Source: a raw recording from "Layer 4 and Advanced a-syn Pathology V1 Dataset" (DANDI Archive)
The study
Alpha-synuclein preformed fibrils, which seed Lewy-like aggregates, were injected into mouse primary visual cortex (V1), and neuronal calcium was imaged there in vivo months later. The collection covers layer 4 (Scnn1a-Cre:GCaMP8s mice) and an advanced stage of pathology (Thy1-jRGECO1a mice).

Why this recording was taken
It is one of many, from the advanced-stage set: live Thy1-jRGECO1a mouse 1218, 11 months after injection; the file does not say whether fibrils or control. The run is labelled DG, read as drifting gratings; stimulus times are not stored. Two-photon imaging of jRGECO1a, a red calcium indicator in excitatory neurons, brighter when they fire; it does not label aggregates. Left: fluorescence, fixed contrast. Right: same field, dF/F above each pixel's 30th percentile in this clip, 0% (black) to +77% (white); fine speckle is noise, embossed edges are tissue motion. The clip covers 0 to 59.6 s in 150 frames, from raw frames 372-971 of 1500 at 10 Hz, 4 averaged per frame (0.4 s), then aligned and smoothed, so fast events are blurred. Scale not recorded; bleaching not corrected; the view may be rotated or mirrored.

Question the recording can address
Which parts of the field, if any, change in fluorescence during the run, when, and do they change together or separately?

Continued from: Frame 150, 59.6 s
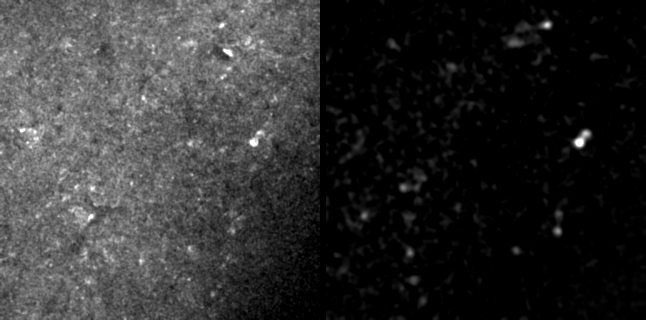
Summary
Excitatory neurons in V1 admit calcium when they spike. jRGECO1a brightens as it binds that calcium and loses half its signal within about 0.1 to 0.4 s [PMC6181368, PMC4846379]; this clip's smoothing stretches that to about a second. In this patch, a few compact sources changed at a time against a weaker neuropil signal. Many are cup- or ring-shaped, so probably cell bodies, and about two thirds of them came back at the same place. The first probable soma held its signal until about 5.6 s, was low by 8.4 s, and was active again around 11, 15, 22.8, 30.4 and 43.6 s. The right-side row, probably three adjacent neurons, was raised at 0.0 s and flared around 7.6, 13.2–14.0, 16.0, 19.2 (upper member), 28.0, 31.6, 42.8, 50.0–51.6, 54.0 and 59.6 s. A lower-edge body fired on and off from 16.8 to about 27 s.

Neuropil rose and fell broadly, to about 9% at 13.2 s and 14% at 45.2 s, and sank by 14.0, 46.4 and 55.2 s. The tissue's fixed texture held steady to about 41 s, so turnover until then is mostly real calcium change. It shifted from 41.6 to about 46 s, and again around 52–54 s, so refocusing probably caused part of the turnover there.

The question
The movie answers this largely for the first 41 s and partly afterwards. Changes occur across the field, mainly in scattered compact sources, which mostly change separately. At 0.0, 36.4 and 45.2 s largely different sets are raised. Some neighbours change together: two right-side row members at 16.0 and 59.6 s, and the lower-right pair near 24, 26.8 and 30.4 s, more often than chance timing would give. Both groups also come apart, at 51.6 s and 34.0 s respectively. A scattered set of about six bodies rises together at 31.2–32.4 s. Neuropil changes together over large areas, but the row flares at 59.6 s while nearby neuropil is almost silent. What remains unresolved is how much of the 41–46 and 52–54 s changes is firing and how much refocusing. Without stimulus times or treatment, no change can be linked to gratings or pathology.

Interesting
1. The right-side row repeatedly reactivates, with its members only partly coupled. Each has its own rounded outline, and the middle one can lag or fire longer than the others, so neighbouring neurons sharing input fit better than one dendrite. Recurrence is certain; the shared input is a guess. A z-stack, fast volumetric imaging and repeated gratings with logged times would help.

2. Some bright bodies barely change, notably the one beside the upper dark gap. They could hold indicator in lysosomes, as jRGECO1a does in V1 [PMC4846379], or, in an ageing mouse, autofluorescent lipofuscin; quiet or unhealthy neurons are alternatives. Their stability is clear, their identity a guess. Spectral imaging and later staining for LAMP1, lipofuscin and phosphorylated alpha-synuclein in the same tissue could test this.

3. Neuropil can rise with or without tissue movement. At 13.2 s it rose everywhere while texture and the lower-left vessel-like gap stayed the same, which favours shared synaptic input. From 41.6 to 46 s its largest rise came with a changing texture and many bodies seen for the first time. In another run from this mouse, most large neuropil rises came with brief texture changes, so locomotion or arousal may drive both, though vessel pulsation is possible. My confidence is moderate. A calcium-insensitive label, and running and pupil records, could separate these.

